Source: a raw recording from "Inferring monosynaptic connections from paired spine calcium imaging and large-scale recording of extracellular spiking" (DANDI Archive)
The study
The authors grow embryonic Wistar rat cortical neurons on high-density microelectrode arrays of 26,400 electrodes. They image calcium in dendrites and spines while about 1,000 electrodes record spiking across the network, and ask whether the neuron driving a given spine can be identified by matching the spine's calcium signal to the recorded spike trains.

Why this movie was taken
It is one of many paired recordings, here from culture 2765, and was not chosen for what it shows. Activity is spontaneous; no stimulus or drug is recorded. One grey panel shows the whole field in a single spinning-disk confocal plane. The calcium indicator is not named; brighter means higher calcium. Any faint regular grid is the chip's electrodes. At the same time 59 units were sorted from the electrodes, not necessarily the cells in view. Imaging was at 9.8 frames/s; three raw frames are averaged per movie frame (about 0.31 s), giving 180 frames from 0 to 54.92 s, an excerpt (raw frames 51-590 of 1200). Pixels are binned 2x2, with fixed contrast and gamma 0.6; motion and bleaching are not corrected. Averaging may blur brief events, and small structures may be poorly resolved. Scale is not recorded.

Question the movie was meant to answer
Does fluorescence change during spontaneous activity, and if so where, when, and how locally or widely across the field?

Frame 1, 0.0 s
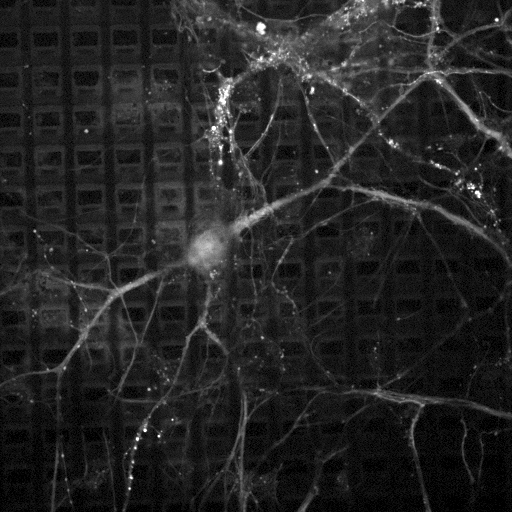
A cultured rat cortical neuron sits on the electrode array, its soma giving rise to one thick, apical-like dendrite that forks some distance out, and to thinner dendrites on the opposite side. Dendrites of other neurons, and fine processes that are probably axons, cross the same field, so this is a piece of a connected network. In such neurons, glutamate released onto a spine opens AMPA and NMDA receptors, and calcium entering through NMDA receptors can stay largely within that spine. When the cell itself fires, back-propagating action potentials open voltage-gated calcium channels and raise calcium through much of the dendritic tree. Pumps and exchangers then clear it over tenths of a second to seconds. The recording therefore tests whether spontaneous activity appears as local synaptic signals, cell-wide firing or shared network bursts.

The soma and main dendrites are evenly and moderately bright, with no branch or segment standing out, which fits a resting level of indicator, though one frame cannot establish a baseline. The soma looks soft-edged, probably because much of it lies outside the confocal plane. The brightest beads cluster along the tangled processes above the soma and on one thin lower neurite; they could be varicosities, indicator-filled organelles or debris, and only a change over time would mark them as active.

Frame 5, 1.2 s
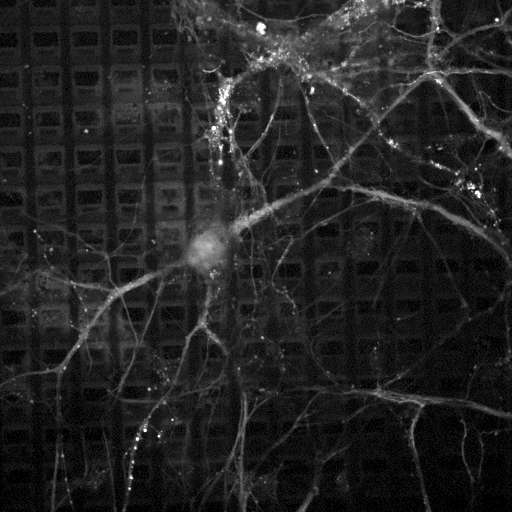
The neuron settles to rest without firing detectably. Over the first 0.6 s its thin outer dendrites lose about a fifth of their brightness and its soma and trunk about a tenth, while the upper-right and lower-right dendrites hold level. A fall limited to this cell and largest in its thinnest branches looks like the end of calcium clearance after an event just before the excerpt, rather than bleaching. From 0.6 to 1.2 s the tree stays almost steady. A network burst or a strong spike train would be expected to raise calcium across the soma and proximal dendrites together, and nothing of that kind appears. Single spikes, or calcium confined to one spine, could still have gone unseen, because a weak transient would be diluted by averaging and much of the soma probably lies out of focus.

Most beads on the lower neurite and in the tangle above the soma also keep a steady brightness. That favours trapped indicator, organelles or debris, although varicosities that are simply silent now would look the same. This quiet stretch gives a provisional baseline for judging later rises.

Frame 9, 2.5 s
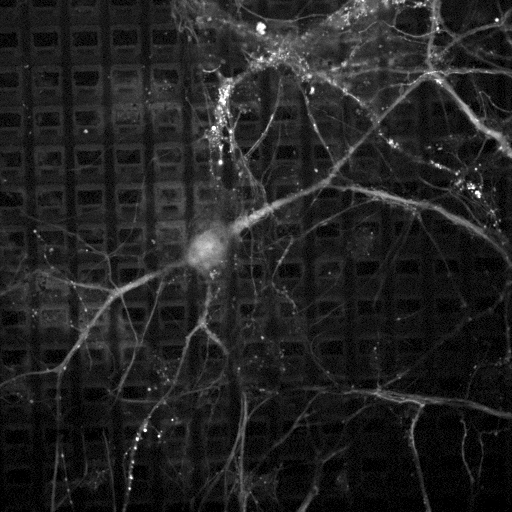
The neuron fired, and connected neighbours probably fired with it in a brief, shared burst. By 1.5 s calcium had risen throughout its soma, the apical-like dendrite with both forks, and the thinner dendrites on the opposite side. Separate-looking dendrites at the upper right and lower right brightened at the same time, although some could be unresolved branches of the same cell. Such a simultaneous rise fits back-propagating spikes opening voltage-gated channels, probably with NMDA-receptor entry from burst input, rather than a single active spine. The rise took less than one 0.31 s frame, so its starting point and direction cannot be resolved.

Calcium was already falling at 1.8 s and was close to resting by 2.5 s. Thin dendrites dimmed sooner than the soma, as expected where a high surface-to-volume ratio lets membrane pumps clear calcium quickly. The beads barely changed during the burst, strengthening the case for trapped indicator or debris, though the brightest may be saturated on the display.

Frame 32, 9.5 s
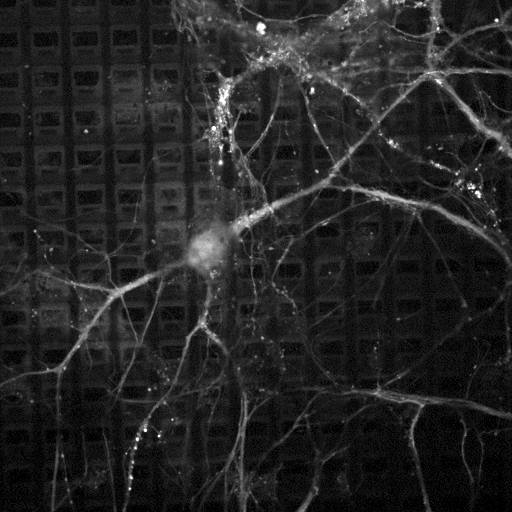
The neuron fired weakly three times after the burst, at 4.3, 7.1 and 9.5 s, each time while the array recorded a peak of network spiking. At 4.3 s the thick upper-right dendrite nearly doubled in brightness, but this cell's soma and dendrites rose only about 25 to 45% and the lower-right dendrites hardly changed. One neighbour therefore fired strongly while this cell was driven modestly, which also shows that the upper-right dendrite belongs to another neuron. At 7.1 s this cell's tree rose about 20 to 30% with little change in either neighbour.

At 9.5 s the apical-like trunk, its forks and the opposite dendrites are up about 30 to 50% and the soma about 25%, with only a small rise at the lower right. Rises on both sides of the cell argue against one active spine and suggest one or a few back-propagating spikes. Thin dendrites can lead the soma because the same calcium influx fills a smaller volume. Bright points along the proximal trunk could be spines or crossing axons. One point on the right-hand fork stayed raised for about two seconds after the shaft had cleared the 4.3 s event; it could be a spine, a crossing bouton or an organelle.

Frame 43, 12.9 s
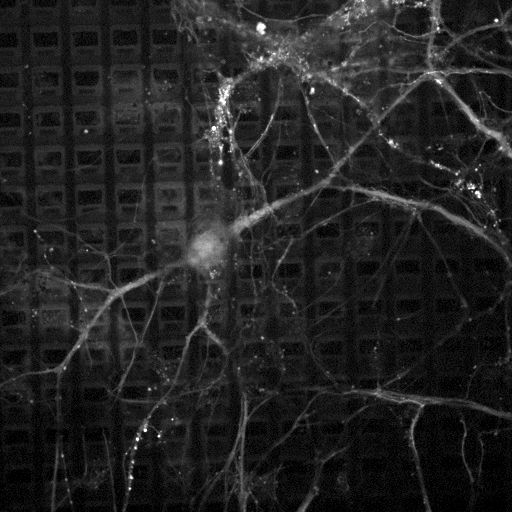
The neuron fired again from 11.0 s, and by 11.4 s its neighbours had joined, so this was a shared burst that built over two frames. The 9.5 s rise had already faded by 10.1 s, so it was a brief transient of its own. At 11.0 s calcium was up along the apical-like trunk, its forks and the opposite dendrites by about 40 to 85%, while the upper-right dendrite was still level. At 11.4 s this cell's dendrites had climbed further, its soma reached about 50% above rest, the upper-right dendrite about 70%, and the lower-right dendrites about 60 to 100%. The array recorded a network peak at 11.1 s. This cell thus rose before the neighbours in view, probably because it was recruited earlier in the burst rather than because it started it.

Calcium was falling by 11.7 s and near rest by 12.3 s, consistent with extrusion and buffering within about a second. Points along the proximal trunk brightened in both events and dimmed between them, which makes a focus shift less likely and suggests spines or active crossing axons.

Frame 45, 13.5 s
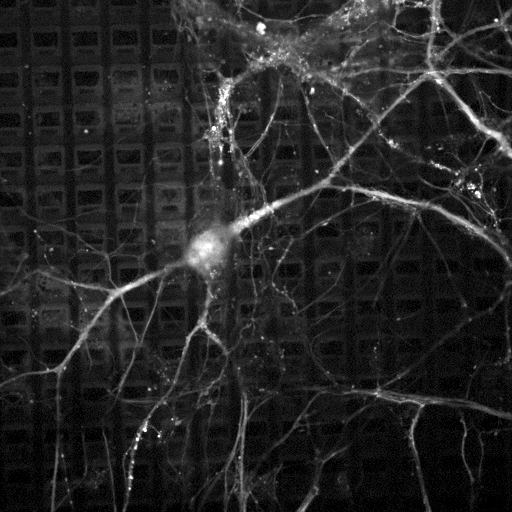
The neuron has fired strongly again as part of a shared network burst, less than 2 s after the previous one. It was at rest at 12.9 s, and by 13.2 s calcium had risen steeply in its soma, apical-like trunk, both forks and the opposite dendrites. The thick upper-right dendrite rose about 170%, and the lower-right dendrites between about 100 and 220%, so the neighbours were recruited as fully as this cell. Recurrent excitation probably drove several spikes per cell, more than at 11.4 s. The array recorded 324 spikes around this peak, its highest so far.

Fine, axon-like threads, barely visible at rest, also lit up across the field and had largely faded by 13.5 s. They are probably axons carrying the burst, with spikes opening their calcium channels. Calcium is falling everywhere, but the soma and thick dendrites remain above rest, as expected if their larger volume slows clearance. On the lower beaded neurite the shaft brightened, and so did the dimmer beads, so it is a living process with at least some beads in calcium-sensing cytoplasm; the brightest beads are too near the display limit to judge.

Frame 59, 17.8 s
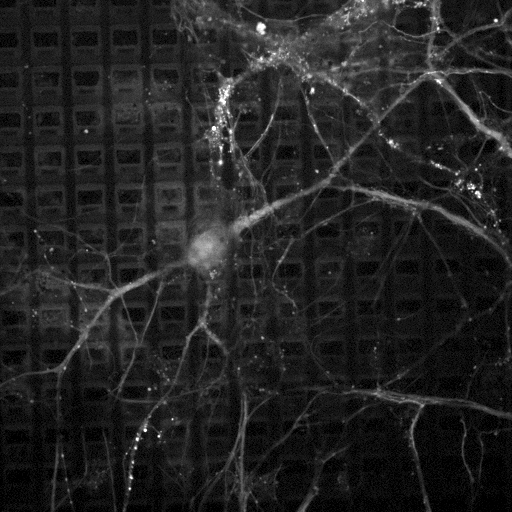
The neuron cleared the calcium left by the shared burst and then fired a smaller event of its own tree at 15.6 to 16.0 s. Most of the burst's fall came by 14.1 s, and the soma, apical-like trunk and opposite dendrites were near rest by 15.0 s. This quick drop followed by a slower tail fits buffering and extrusion by pumps and exchangers. The soma and thick trunk were the last to settle, as expected for their larger volume.

At 15.6 s calcium rose along the trunk, forks and opposite dendrites, and by 16.0 s it stood about 35 to 50% above rest there and about 30% in the soma, before falling by 16.3 s. The upper-right and lower-right dendrites stayed nearly level, yet the array recorded a modest network peak at 15.7 s, so partners elsewhere were active. One or a few back-propagating spikes are the likeliest cause. A short stretch of a thin process below the cell more than doubled in brightness from 16.0 s and stayed raised to about 17.2 s, outlasting the tree. That is a local calcium signal, but its owner and cause cannot be told. By 17.8 s there is no sign of a further burst.

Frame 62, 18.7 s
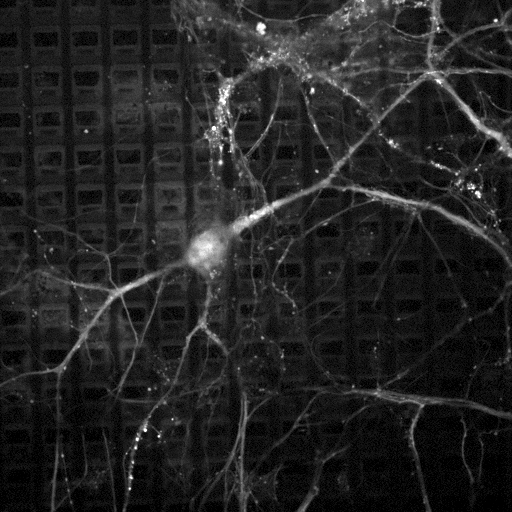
The neuron and its neighbours fired another shared burst, about 5 s after the one at 13.2 s; earlier gaps between bursts, from under 2 s to about 7 s, suggest no fixed rhythm. The cell was at rest at 17.8 s, and by 18.1 s calcium had risen in its soma, the apical-like trunk with both forks, and the dendrites opposite, as expected if back-propagating spikes opened calcium channels throughout the tree. Fine axon-like threads lit up too, and the lower-right dendrites joined more weakly.

The cell's thinner dendrites were near their peak at 18.1 s, while its soma brightened further until 18.4 s. Calcium probably fills and equilibrates through the larger soma more slowly, though continued spiking could add to it. The thick upper-right dendrite also peaked at 18.4 s, at nearly three times its 18.1 s rise, so that neighbour was probably recruited slightly later or fired longer. By 18.7 s the thin dendrites had lost most of their signal while the soma stayed clearly raised, again fitting faster clearance in thin processes.

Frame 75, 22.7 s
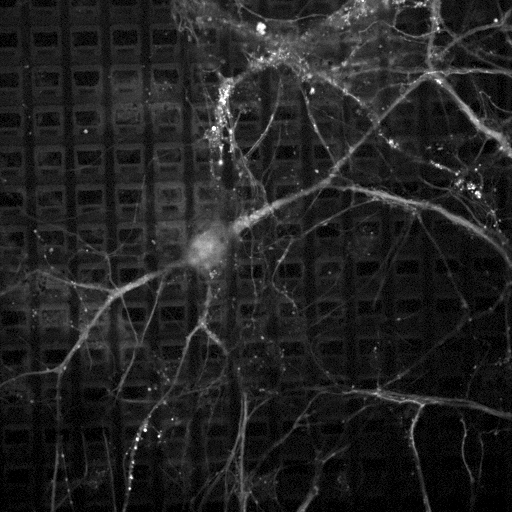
The neuron cleared most of the calcium from the 18.1 s burst within about a second, then stayed quiet until a weak new rise at 22.7 s. The soma and proximal apical-like trunk were still raised at 19.3 s but close to rest by 19.9 s, and they changed little from 20.9 to 22.4 s. This repeats the fast fall and slower tail seen after 13.2 s, so buffering and extrusion appear to have kept pace with repeated bursts, with no obvious calcium build-up.

At 22.7 s the proximal trunk, its forks and the dendrites opposite are about 12 to 24% brighter than at rest, while the soma rises little. The lower-right dendrites have risen by about 20 to 30%, at least as much as this cell, and the upper-right dendrite only by about 5%. Activity is therefore shared with some neighbours from the start, and the lower-right cell may be slightly ahead. That spread fits one or a few back-propagating spikes rather than input to a single spine. With only one raised frame, this could be the onset of a larger event or end here.

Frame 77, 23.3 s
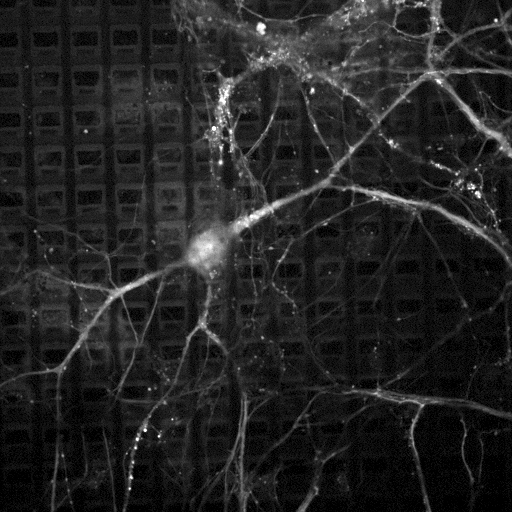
The neuron and its network fired another shared burst, so the weak rise at 22.7 s was probably its onset rather than a small event of its own. By 23.0 s calcium had climbed steeply in the soma, the apical-like trunk, both forks and the opposite dendrites. The lower-right dendrites rose about 110 to 200%, more than the thick upper-right dendrite at about 100%, the reverse of the 18.1 s burst. Since the lower right was also up at 22.7 s while the upper right was not, the neighbours' share and order differ from burst to burst. The modest first frame could mean that a few spikes preceded the main volley, or that the volley began late in that averaging window.

Fine, beaded threads beside the proximal trunk lit up at 23.0 s and largely faded by 23.3 s, as expected if spikes invaded axons, whether this cell's or its partners'. The soma and thick trunk remain raised while thinner branches have dimmed, repeating the earlier clearance pattern.

This burst came about 5 s after the last, matching the previous gap. Recovery from synaptic depression or after-hyperpolarization might set that spacing, but the earlier gaps were both shorter and longer, so no rhythm is established.

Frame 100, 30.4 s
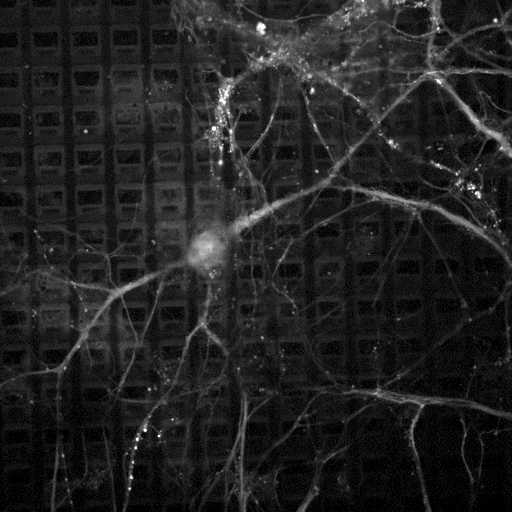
The neuron and its network fired three more times in this interval, at 23.9, 25.2 to 25.5 and 29.1 to 29.5 s. At 23.9 s, before the 23.0 s burst had cleared, calcium rose again in the soma and dendrites, with smaller rises in the neighbours. At 25.2 s the upper-right dendrite rose as much as this cell's tree, and at 25.5 s the soma reached about 70% and the opposite dendrites about 100% above rest, with the lower right joining less. The cell therefore fired strongly about 2 s after a full burst, and any synaptic depression or after-hyperpolarization did not silence it.

After a rest until 28.8 s, calcium rose at 29.1 s in the apical-like trunk, forks, opposite dendrites and both neighbours. The neighbours were already falling at 29.5 s, whereas this cell's soma had doubled its rise, again lagging its dendrites. Calcium was near baseline by 30.4 s.

The array recorded peaks with each event. Gaps of about 1 to 4 s rule out a fixed recovery clock; in disinhibited cortical cultures, irregular spacing has been explained by facilitation combined with synaptic depression and slower adaptation [PMC3795681].

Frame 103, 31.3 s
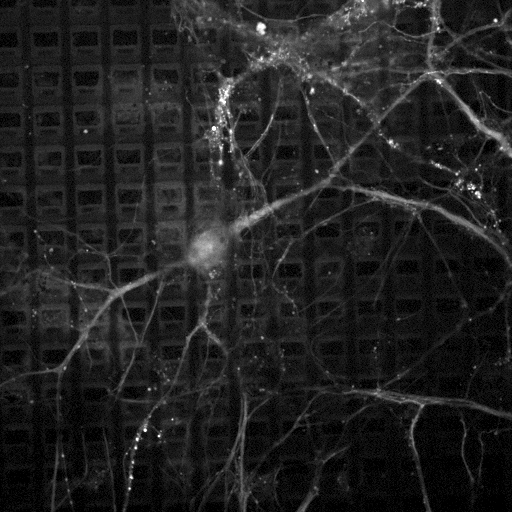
The neuron is finishing its recovery from the burst seen at 29.1 s and has not fired detectably again. Between 30.4 and 31.3 s its soma falls from about 15 to 5% above rest, and the trunk, forks and opposite dendrites fall by a similar amount. This is the slow tail of clearance in the whole cell, after the fast drop that emptied the thin branches first.

The upper-right and lower-right dendrites also stay nearly level, so there is no sign of a shared burst about two seconds after the last one. Such silence is compatible with synaptic depression or after-hyperpolarization holding the network below burst threshold, but it cannot separate these from a simple lack of input. No single spine or branch brightens in a sustained way; weak synaptic signals could still be lost in the averaging.

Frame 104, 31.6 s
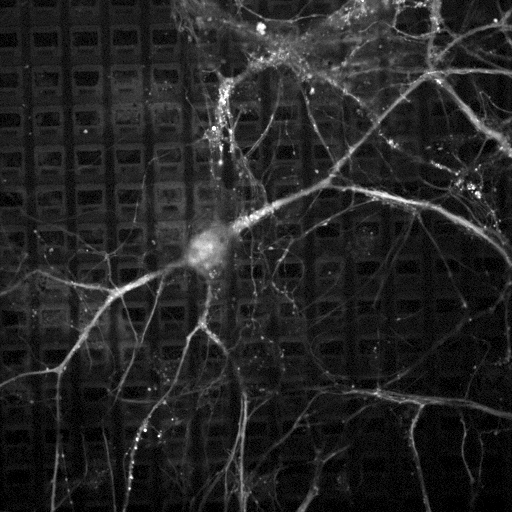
The neuron fired again about 2.5 s after the 29.1 s burst, with the network active but the neighbours in view hardly recruited. Within one frame, calcium rose along the apical-like trunk, both forks and the dendrites on the opposite side, while the soma brightened only about half as much. This spread fits back-propagating spikes opening voltage-gated channels throughout the tree. The thick upper-right dendrite and the lower-right dendrites rose only about 10 to 25%, against about 60 to 130% in this cell's dendrites, which supports their belonging to other cells.

The array recorded a network peak of 235 spikes at this moment, so this cell was not firing alone. Several fine, winding threads also lit up, near the soma, beyond the opposite dendrites and at the far upper right. They are probably axons: some could be this neuron's own collaterals, invaded by the same spikes, and others could belong to active partners outside the field.

Any after-hyperpolarization or synaptic depression left by the last burst was therefore not enough to keep this cell silent. As at 22.7 s, though, this single raised frame could still be the onset of a larger event.

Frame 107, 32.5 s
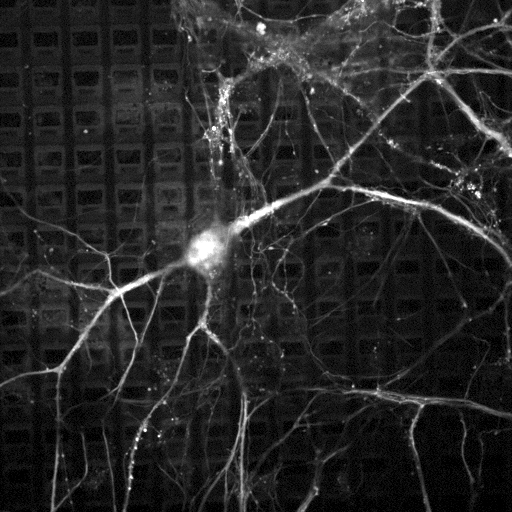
The neuron kept firing for about a second instead of giving one brief volley, and its neighbours joined at the end. Its soma brightened step by step from 31.6 to 32.5 s, to at least 150% above rest, while the apical-like trunk and opposite dendrites stayed bright. Thin dendrites lost their signal quickly after earlier bursts, so their persistence here points to continued calcium influx, most likely from a train of back-propagating spikes, with the slowly filling soma summing them. The soma and trunk partly reach the display limit, so their peaks are minimum values.

Until 32.2 s the thick upper-right dendrite stayed within about 12% of rest and the lower-right dendrites rose modestly. At 32.5 s both rose to about 50 to 60%, so the network caught up with this cell late. The array's second peak came at 32.2 s. Fine threads were recruited unevenly: a long one crossing the opposite dendrites brightened from 31.9 s, while one to the upper left of the soma had dimmed by 32.5 s. These are probably neurites active at different times, suggesting staggered partner firing. Whether sustained synaptic drive or intrinsic currents prolonged this cell's firing cannot be told.

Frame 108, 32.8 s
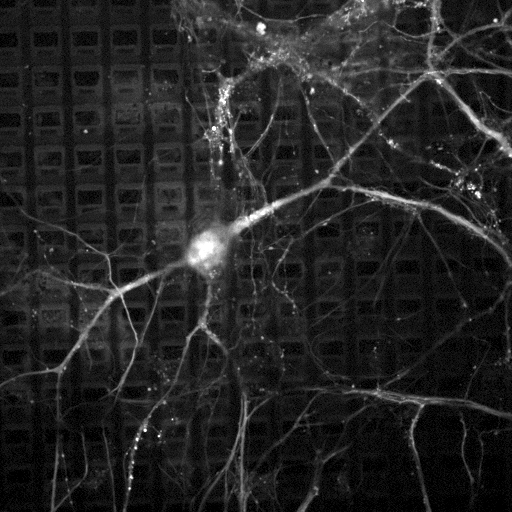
The neuron has probably stopped its spike train, or slowed it sharply, and is now clearing calcium. In one frame its apical-like trunk, both forks and the dendrites on the opposite side dim together, the thin ones to less than half of their rise, while the soma keeps about 85% of its own, although its centre may be saturated on the display. A drop across the whole tree at once fits back-propagating spikes no longer reopening calcium channels, so pumps and buffers win quickly in the dendrites and only slowly in the soma. This supports the earlier reading that continued influx had kept the dendrites bright.

The long thin process crossing the opposite dendrites keeps about two thirds of its rise, more than the thicker branches beside it. Surface-to-volume ratio alone would predict the reverse, so it probably belongs to another cell that is still firing or fired later. Winding threads near the proximal trunk have dimmed. The upper-right dendrite falls by about a quarter of its 32.5 s rise and the lower-right dendrites by more than that, so the neighbours' late volley was brief too.

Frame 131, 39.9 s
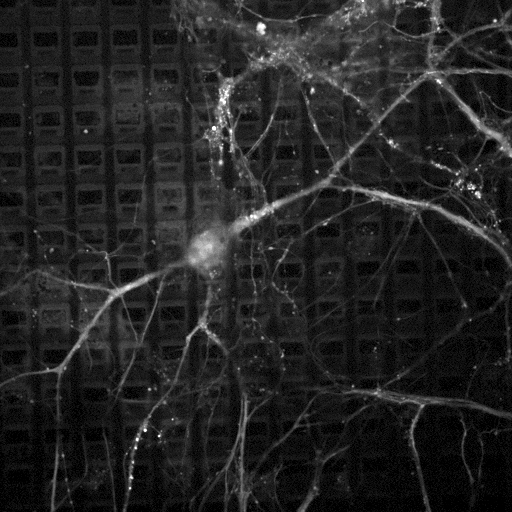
The neuron spent several seconds clearing the calcium from its spike train, then fired again, weakly, from 39.6 to 39.9 s. Its dendrites were close to rest by 34.1 s, while the soma, still raised then, dimmed more slowly until about 37.4 s. That somatic tail outlasts those after the brief bursts, as expected if sustained influx left more calcium to extrude. The long train may also have prolonged after-hyperpolarization, or input may simply have been lacking.

At 36.2 s, with the whole tree and both neighbours at rest and no array peak, a short stretch of the thin process crossing the opposite dendrites brightened by about two thirds and stayed partly raised. Local synaptic input or calcium release from stores could cause this, though a moving organelle is possible.

At 39.9 s calcium is up about 40 to 80% along the apical-like trunk, both forks and opposite dendrites, and about 40% in the soma, fitting a few back-propagating spikes. Points on the proximal trunk brighten again, as at 9.5 and 11.0 s. The upper-right and lower-right dendrites stay nearly level, yet the array recorded 167 spikes, so other partners were active. Away from its already raised stretch, the crossing process stays dim while the opposite dendrites brighten, strengthening the case that it belongs to another cell.

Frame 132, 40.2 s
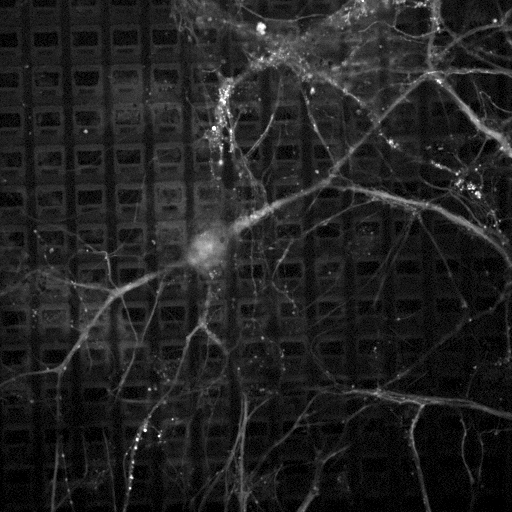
The neuron is already clearing the calcium from the 39.9 s event, which makes that a brief response, probably to one or a few spikes, rather than the start of a train like the one at 31.6 s. Within one frame the apical-like trunk, its forks and the dendrites opposite dim together and lose about 65 to 80% of their rise. The soma loses about 60% of its own, only slightly less, so after this small load the soma clears almost as fast as the branches. This again fits pumps and buffers emptying thin processes first once back-propagating spikes stop reopening calcium channels, and suggests that the long somatic tails follow larger calcium loads.

The points along the proximal trunk fade with the shaft, so they give no sign of longer-lasting synaptic calcium of their own; whether they are spines or crossing axons stays open. The upper-right and lower-right dendrites remain nearly level, so the neighbours in view did not follow this cell.

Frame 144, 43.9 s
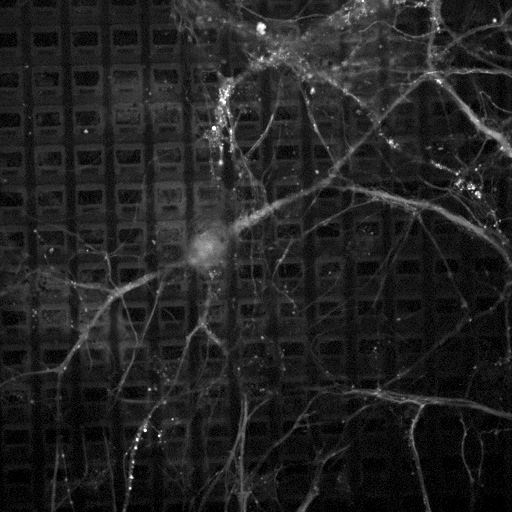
The neuron finished clearing the calcium from its 39.9 s event and then rested, with no clear firing up to 43.9 s. Most of the remaining dendritic signal had gone by 40.8 to 41.4 s, and the soma was level by the same time, again as expected after a small load. The points on the proximal trunk also faded back toward the shaft and did not flash separately, so there is no sign of spine-confined input there, although weak or very brief signals could be missed. The short stretch of the thin crossing process stayed mildly raised while the rest of the tree was quiet, so calcium there was handled locally.

The upper-right and lower-right dendrites stayed level; they last rose clearly at 32.5 s. The array shows no network peak after 39.6 s either, so the whole culture was quiet for several seconds. Too few partners were probably active together to ignite it. At 43.6 and 43.9 s one fine thread between the lower dendrites of this cell roughly doubled in brightness while everything around it stayed at rest. It is probably an axon whose cell has begun to fire ahead of the others.

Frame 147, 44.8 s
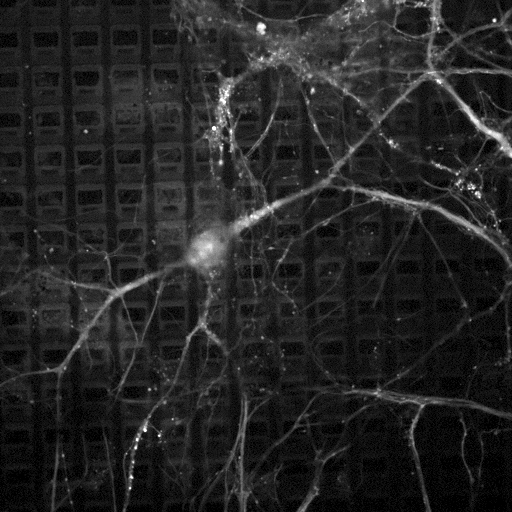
The neuron and its network fired a shared burst at 44.2 s, about 12 s after the neighbours in view last joined it, showing that the network could still ignite after this long gap. The array recorded 373 spikes, its largest peak. Within one frame calcium rose steeply in the apical-like trunk, both forks, the opposite dendrites and the thick upper-right dendrite, and more modestly in the soma and lower-right dendrites. Fine threads beside the trunk, among the forks and below the soma lit up too, including the one that was active just before. They are probably axons carrying the volley, and most had faded by 44.5 to 44.8 s.

The upper-right dendrite was already very bright at 44.2 s, so the later peak seen in the 18.1 s burst is not a fixed recruitment order. The soma rose a little further at 44.5 s while thin dendrites were falling. By 44.8 s thin branches had lost most of their signal, while the soma and the thick upper-right dendrite stayed raised, again fitting slower clearance in larger volumes. This quick fall indicates a brief volley rather than a train like that at 31.6 s. Irregular gaps favour chance ignition by enough co-active partners over a fixed recovery clock.

